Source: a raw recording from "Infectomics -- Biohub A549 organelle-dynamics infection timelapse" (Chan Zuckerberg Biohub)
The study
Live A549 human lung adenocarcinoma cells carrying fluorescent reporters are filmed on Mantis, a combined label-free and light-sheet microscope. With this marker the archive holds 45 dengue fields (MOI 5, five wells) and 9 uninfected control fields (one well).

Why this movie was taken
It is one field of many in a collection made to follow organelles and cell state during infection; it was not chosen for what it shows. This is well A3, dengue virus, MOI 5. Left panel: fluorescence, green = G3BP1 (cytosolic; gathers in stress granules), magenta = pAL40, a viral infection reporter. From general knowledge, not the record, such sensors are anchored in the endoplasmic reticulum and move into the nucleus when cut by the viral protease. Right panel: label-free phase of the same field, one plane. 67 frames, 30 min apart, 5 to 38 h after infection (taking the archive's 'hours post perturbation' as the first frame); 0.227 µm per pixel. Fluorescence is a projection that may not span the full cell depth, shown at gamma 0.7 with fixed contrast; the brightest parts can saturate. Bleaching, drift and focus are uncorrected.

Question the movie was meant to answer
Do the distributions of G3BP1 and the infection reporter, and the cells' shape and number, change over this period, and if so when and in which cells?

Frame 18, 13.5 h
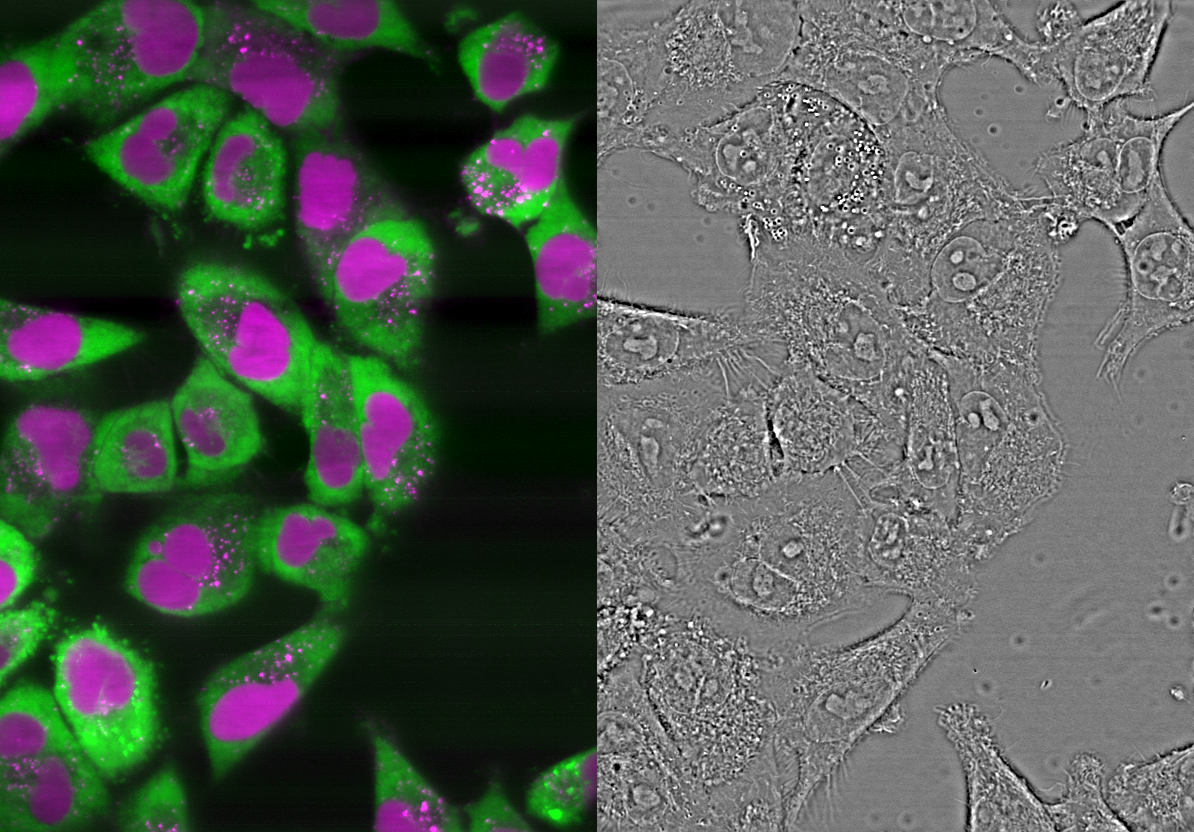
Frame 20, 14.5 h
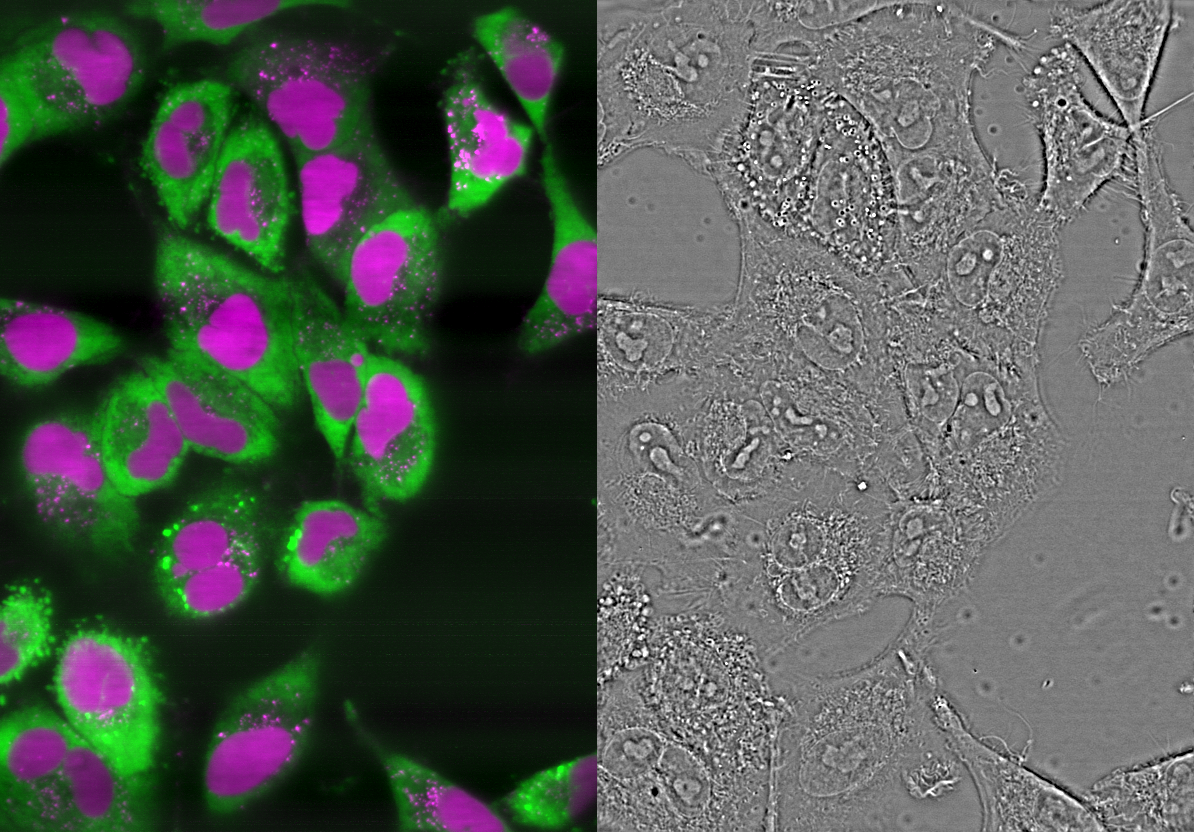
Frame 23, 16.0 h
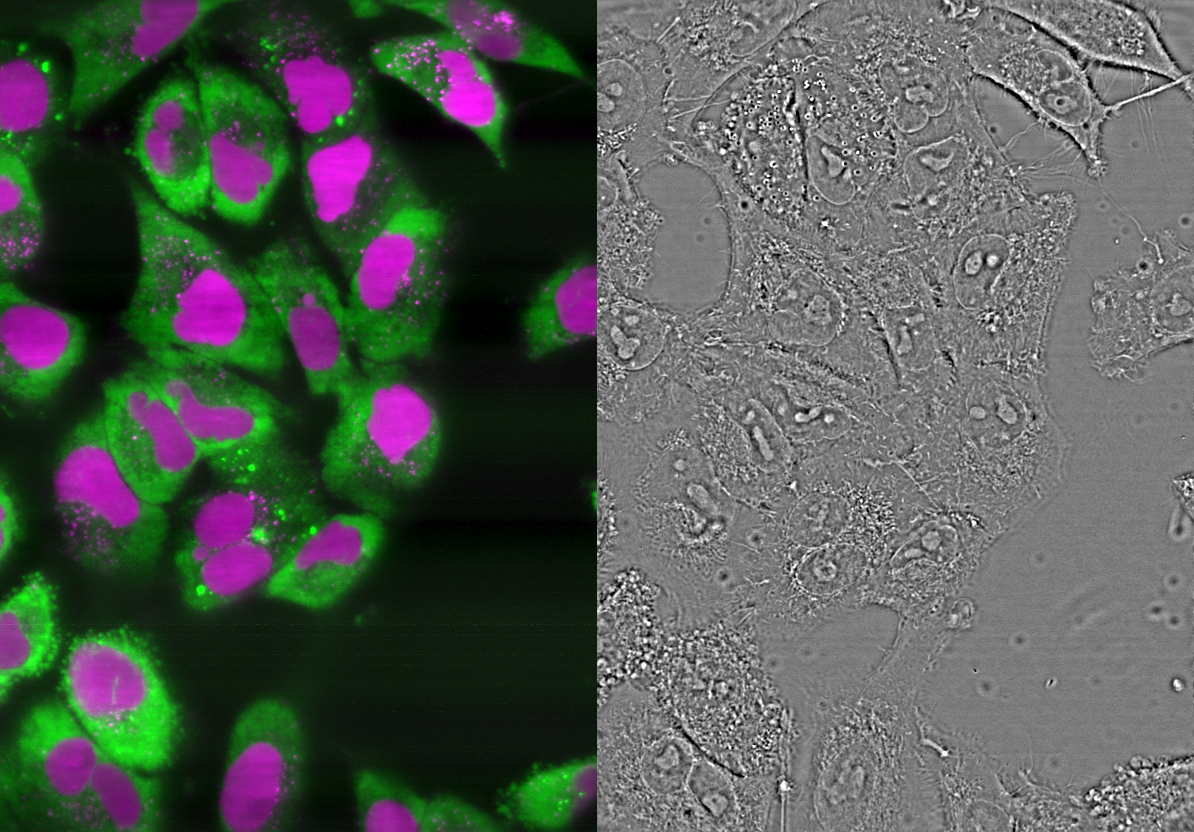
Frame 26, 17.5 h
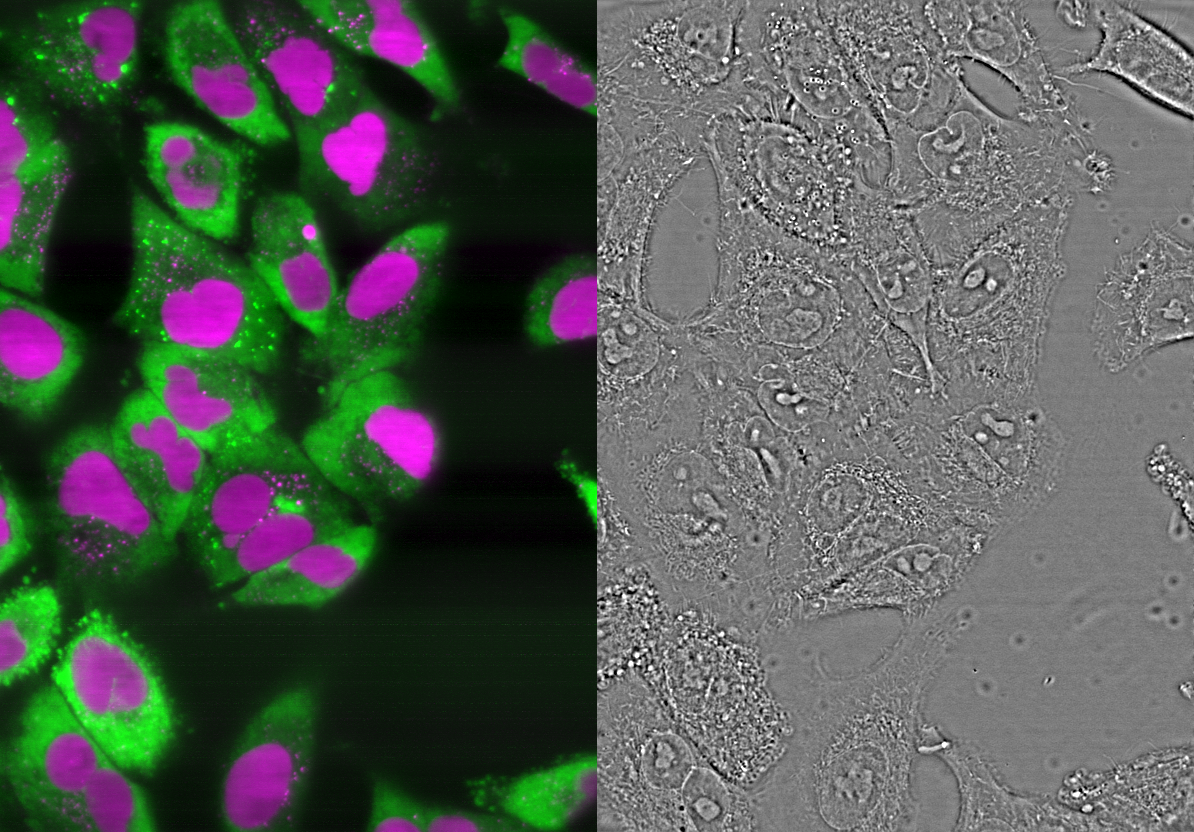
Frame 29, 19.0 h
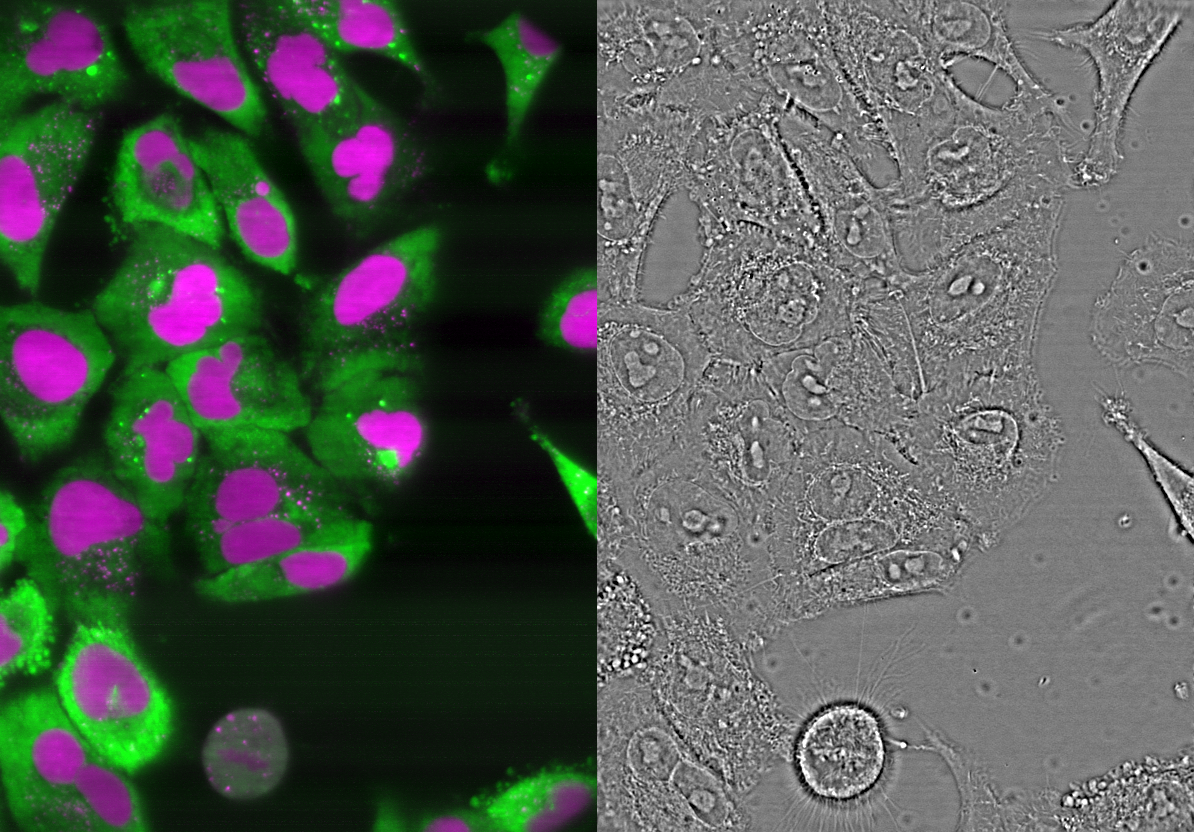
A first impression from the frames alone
A micronucleus-like body concentrates pAL40 above the main nucleus and persists for about 22 h. Seen: a small round pAL40 body lies beside the nucleus by 14.0 h, moves clear by 17.0 h, is then brighter than the nucleus, and remains as a single object until 36.0 h; it is not seen at 37.0 h. It excludes G3BP1. Established: many micronuclei have weak import and fragile envelopes, so a long-lived one brighter than the nucleus would be unusual. Inference: it may be an import-competent micronucleus with little export, a micronucleus that trapped reporter, or a cytoplasmic aggregate. If it is a micronucleus, its disappearance could be rupture, which can expose DNA to cGAS; dengue is known to antagonise cGAS-STING signalling. The cell gains G3BP1 foci at about 25 h and blebs at 26 to 28 h, but the body is still intact then.

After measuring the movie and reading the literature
A bright, long-lived mini-nucleus in an infected cell
In one dengue-exposed lung cell, a small round body about 3.5 micrometres wide, probably a micronucleus (a stray piece of nucleus, though its DNA was not stained), looked about twice as bright in the nucleus-seeking infection reporter as the main nucleus for most of 22.5 hours, then came to lie against the nucleus and could no longer be seen.

When a cell divides badly, a stray piece of chromosome can gain its own envelope and become a micronucleus. These are usually described as weak importers with fragile envelopes. Is the small bright body in this dengue-exposed A549 cell one? No DNA or envelope marker was filmed, so identity and cause cannot be tested here.

The body is real: one object in one cell, followed in 46 of 46 frames from 14.0 to 36.5 h. It is 3 to 4 um across and evenly filled. With display gamma undone, its reporter signal is a median 2.0 times that of its own nucleus and above 1.3 times in 41 of 46 frames; 14 frames are near saturation, and the nucleus chosen shifts a few ratios. It is not always bright: it falls near nuclear level at 14.5-16, 19, 24 and 34.5 h and recovers. Projection should not make a thin body brighter than a nucleus, but leaving the projected depth could cause dips. Brief rupture is not excluded.

Two measurements favour a nuclear compartment, neither cleanly. G3BP1 is reduced (0.39 of cytoplasm), though less than in the nucleus (0.22). In phase the body is dark in 42 of 46 frames; in four, including three of its brightest, it is lighter than most cytoplasm, which an aggregate would also give. A vacuole would be dark too, but neighbours' vacuoles hold no reporter.

Three comparison bodies were seen: in B2 (about 0.7 of nuclear signal by detector), in B1 (equal to its nucleus by eye) and in the uninfected field (as dark as its nucleus). Such bodies do not need dengue. None of the three is brighter than its nucleus, so the excess brightness is a single case, and the search was not a census.

Origin and end are insecure. The mother divided at about 12.5 h and the daughter nuclei were loaded by 13.0 h, yet the body is absent from the projection at 13.0 and 13.5 h and then appears beside a neighbour. At 36.5 h it touches the nucleus, a boundary still visible in phase; later it is not seen. Hiding, fusion and rupture cannot be separated, and nothing here bears on cGAS.

The nearest paper opened shows intact micronuclei importing NLS reporters; others stress weak import. What is left is one example, about twice nuclear brightness, lasting 22.5 h. An export defect would explain it without virus; I recall such work but could not find it. Verdict: a probable micronucleus, a new case of a known kind, with no shown link to the virus.

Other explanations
1. Vacuole, lysosome or ER-derived compartment holding reporter: about 13%. For: phase-dark, sealed, absent at frames 17-18, brighter than the nucleus. Against: neighbours' vacuoles are dark in both channels.
2. Reporter aggregate: about 9%. For: very bright; phase-bright in 4 of its brightest frames (19, 25-27); early pAL40 puncta exist. Against: phase-dark in 42 of 46 frames, evenly filled, brightness falls and recovers.
3. Nuclear bleb on an unresolved stalk, or a body from the neighbour: about 3%. First seen on the border with the neighbour, so transfer is not excluded.
4. Dips at 38-39 and 60-61: focus (about 70%) or brief rupture and resealing. Both predict lower pAL40 and a shallower G3BP1 hole; the smaller apparent size favours focus.
5. Disappearance as hiding over or under the nucleus, fusion, or rupture: cannot tell. Hiding favoured because it was already touching while the cell contracted. No evidence bears on cGAS.

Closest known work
Nearest opened: PMC8605325 (opened in part). RPE-1 micronuclei; 3xGFP-NLS marks intact ones, almost all can import, larger ones are more stable. Same: NLS reporter in intact micronuclei. Differs: no infection, and no level above the nucleus in the passages read. What is left as new: one body about twice nuclear brightness, in a dengue-exposed cell, followed for 22.5 h.
PMC8080619 (opened in part): review; defective import, frequent rupture, reincorporation at the next division. Differs: leads one to expect dim or ruptured micronuclei.
PMC10322708 (opened in part): import defects even before rupture. Opposite direction to the bright body.
PMC9640912 (opened in part): ER-anchored NLS reporter cut by DENV protease, nuclear from about 8 h. Same principle; no micronuclei in the passages returned.
PMC7354628 (abstract only): NS2B3 implicated in nucleoporin cleavage; untested link.
PMC10011430 (abstract only): DENV protease cleaves cGAS.
PMC8530504 (abstract only): micronuclei in SARS-CoV-2 syncytia.
Recalled, not found and not opened: Hatch laboratory work on low RCC1 and an export defect in micronuclei, which would explain the brightness without virus. A lead only.

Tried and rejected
Three automatic searches for small G3BP1-excluding pAL40 bodies. The first found the known body and several nuclear lobes. The second missed the known body, so its nulls do not count. The third found it (two tracks, ratios 2.02 and 2.12) and one body in B2 (0.69), none in B1, A2 or control, but missed the B1 body seen by eye, so it is not a census; in the control the reporter is not nuclear, so its null there says nothing. A first tracker failed. Testing rupture by nuclear or cytoplasmic pAL40 was uninformative. Red and blue are identical, so magenta is one channel.

